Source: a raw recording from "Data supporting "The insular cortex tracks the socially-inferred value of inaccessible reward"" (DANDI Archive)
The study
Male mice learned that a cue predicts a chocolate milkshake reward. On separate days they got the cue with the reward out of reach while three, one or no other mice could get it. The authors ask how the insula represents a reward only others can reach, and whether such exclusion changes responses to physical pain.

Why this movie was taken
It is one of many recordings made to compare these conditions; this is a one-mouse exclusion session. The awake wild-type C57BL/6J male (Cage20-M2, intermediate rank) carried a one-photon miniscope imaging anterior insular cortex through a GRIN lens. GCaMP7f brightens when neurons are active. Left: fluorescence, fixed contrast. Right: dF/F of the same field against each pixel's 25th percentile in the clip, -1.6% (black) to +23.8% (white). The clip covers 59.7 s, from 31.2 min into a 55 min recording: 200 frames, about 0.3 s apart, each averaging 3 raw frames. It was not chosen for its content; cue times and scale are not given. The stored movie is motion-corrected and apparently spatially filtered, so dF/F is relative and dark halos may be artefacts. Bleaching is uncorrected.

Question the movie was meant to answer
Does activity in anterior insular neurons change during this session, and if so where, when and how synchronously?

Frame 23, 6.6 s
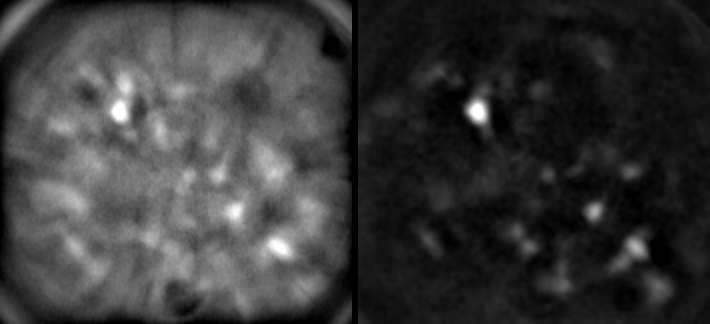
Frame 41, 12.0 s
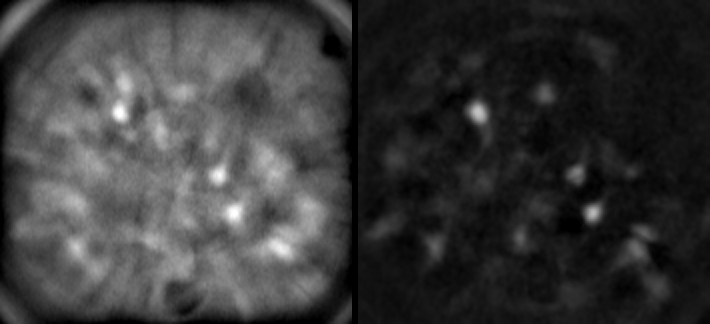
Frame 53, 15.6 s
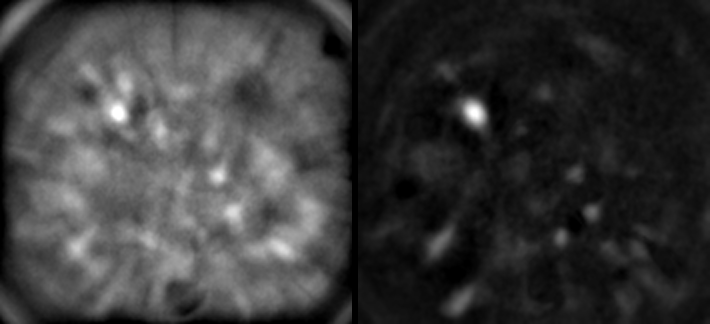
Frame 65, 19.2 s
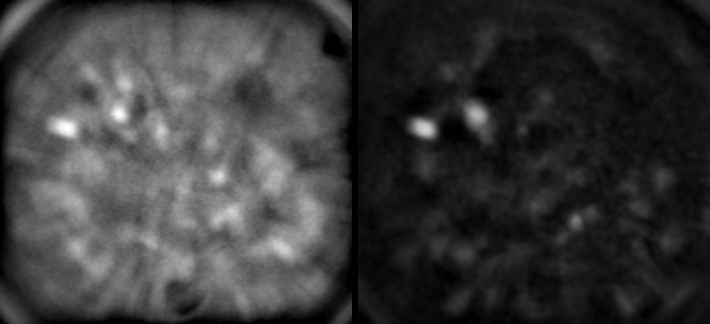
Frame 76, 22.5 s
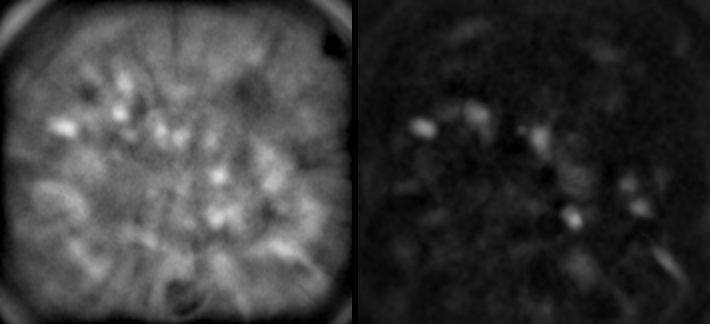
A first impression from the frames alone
Several neurons sit below baseline at their own position seconds before they fire. Seen: dark spots in dF/F lie close to cells that light up soon after. The larger central neuron's site is dark at 3.3-5.1 s before it fires from 6.9 s, and again at 35.7-37.5 s before it fires at 39.6 s. The upper-left neighbour's site is dark near 13.5-15.3 s before its rise from 15.9 s. A small lower-central cell appears by 17.4 s where a dark spot stood at 15.6 s. The left-hand patch builds from 37.5 s where 30-36 s was dark. Inference: if these cells fire tonically, a pause, perhaps from inhibition, could precede their bursts. Simpler explanations are strong: a percentile baseline set above rest makes any variable cell look dark when quiet, and spatial filtering adds dark surrounds near bright cells. The notes dismissed single dark patches but did not test this repeated order.

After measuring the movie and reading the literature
Dark spots before firing are mostly a baseline effect
Some insular neurons do look darker than "baseline" just before they light up, but across 398 measured firing events this was on average just the end of their normal fading, with no general extra pause, although one cell's dip remains only partly explained.

A neuron that pauses just before it bursts would suggest inhibition followed by rebound. The decisive test, unfiltered data over 55 min, cannot be run here, and one named cell stays only partly explained.

Seen: all five named dark spots are in the pixels, three centred on the cell. The large central cell reads about -3% at 4.8 s and -2.5% near 37 s, the upper-left neighbour -4.1% at 15.0 s, against frame noise of 0.3-0.5%. The pattern is not general: 27% of 52 onsets in this movie start below the 25th percentile, and 5 of 17 dips were followed by firing within 3 s, with 4 cut off by the clip end.

Tested: cells fade over several seconds, so a 25th percentile taken over 60 s can sit above a cell's true floor. If a pause were added, brightness before onset should fall below the extrapolated fade. In 398 events from 263 regions in six movies it does not: median +0.06%, interval -0.11 to +0.20. Planted short dips of 0.5% and 1% were recovered. That fit would hide most of a 6 s pause, so I repeated it with 6 s held out: +0.02% in 297 events, against -2.11% when a 2% pause was planted. Pseudo-onsets in the same quiet intervals look the same. This concerns the typical event; 24% of single residuals are below -1%, so rare pauses are not excluded.

Against this reading: of the three named dips that could be fitted, one undershoots (-1.12%); the strong cell before 34.5 s undershoots by 3.3% with an unreliable fit. Onsets below -1% are commoner than in most no-pause simulations. Matched-quiet percentiles are low in four other movies. The time-matched level is -1.31%, but no-pause simulations run from +1.0 to -2.8%.

Processing could have produced most of this. The percentile baseline depends on the 60 s excerpt. Filtering darkens tissue 24-40 display px from a brightening cell by several per cent of its rise. Averaging three frames would blur a dip, not create one. Halo explains little of the large cell's dip, and perhaps a quarter of the upper-left neighbour's last fall: -2.1% against a surround median of -0.56%. That fall runs with its neighbour's rise, its excess depends on the fit, and it is a single event. Its cause is untested.

The source paper allows negative transients but, in passages read, does not analyse pre-onset activity. The nearest paper opened, PMC7815594, treats negative deviations. Nothing new is established.

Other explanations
(a) Spatial-filter halo: contributes at one or more sites 80%, main cause about 12%. Seen: at rises, tissue 24-40 display px away falls by about 5-8% of the centre's rise in five movies, 2-6% in the sixth. Against: an average-kernel model gives only 0.2-0.3% of the large cell's 2.5% dip and 0.14% at the upper-left neighbour. (b) True pause or inhibition before firing: about 3% as a general effect. The median tests exclude a common short pause of about 0.5%, not pauses in a minority of events. (c) A single-cell pause in the upper-left neighbour: about 6%. It fell 2.1% from about 13.2 to 15.0 s, frame by frame as the strong cell rose 4.2%. Of 36 discs on a circle of 55 px round the strong cell, median change is -0.56%, 67% fall, 22% fall by 1% or more and 3% by 2.1% or more, so the general halo explains perhaps a quarter. Its excess below its own decay is -0.8 to -2.7% by exponential fit and +1.3 to -2.3% by linear fit, depending on the window: unresolved, n=1. (d) Bleaching, drift or focus, under 2%: flat global mean, local dips. (e) Gradual end of firing rather than sensor decay causes the slow tails: untested.

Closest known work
Nearest opened: PMC7815594 (opened, passages): negative deviations from baseline in calcium imaging, explained by inhibition of tonically active cells. Same: dips below baseline. Differs: it does not concern dips preceding bursts in the passages read; here the dips on average match the decay. Left as new: nothing established, only an unresolved single event. PMC11017743 (opened, passages): lidocaine reveals the true baseline of spontaneously active sensory neurons. Same: true floor seen when activity stops. Differs: DRG, pharmacological. PMC5871355 (opened, passages): CNMF-E; negative dips surrounding neurons in PCA/ICA components. Same: surround negativity from processing. Differs: demixing artefact, not this movie's filter. PMC7529241 (abstract only): agranular insula Social-ON and Social-OFF cells; same region and method, behaviour-locked rather than pre-onset.

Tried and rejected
Corrected from my first draft: I said other points at the upper-left neighbour's distance fell by 1-1.7%. That picked the falling directions; several rose, and the median is -0.56%. Higher onset chance in dips (14.7% against 6.8% per 3 s here; 14-33% against 9-15% elsewhere): not evidence, since no-pause simulations give 3-7 fold. Matched-quiet percentile below 0.5 in four other movies (0.26-0.32, p 0.016 or less in each; main 0.50): against my reading, but its comparison frames start 6 s after an onset and events 9 s, which biases it downward. Time-matched difference: negative, indecisive. Main-movie pre-onset residual is slightly above pseudo-onsets (p=0.045). Halo as sole cause: rejected for the large cell. Limits: regions were picked 8 px apart with 6 px radius, so some overlap and cells are not fully independent; several cells saturate the 8-bit display (up to 27% of frames at one peak), affecting peaks and perhaps fitted decays, not dips. Searches 17 and 21 found no close report of pre-burst pauses in insula. Not testable: unfiltered full recording, cue times, behaviour.

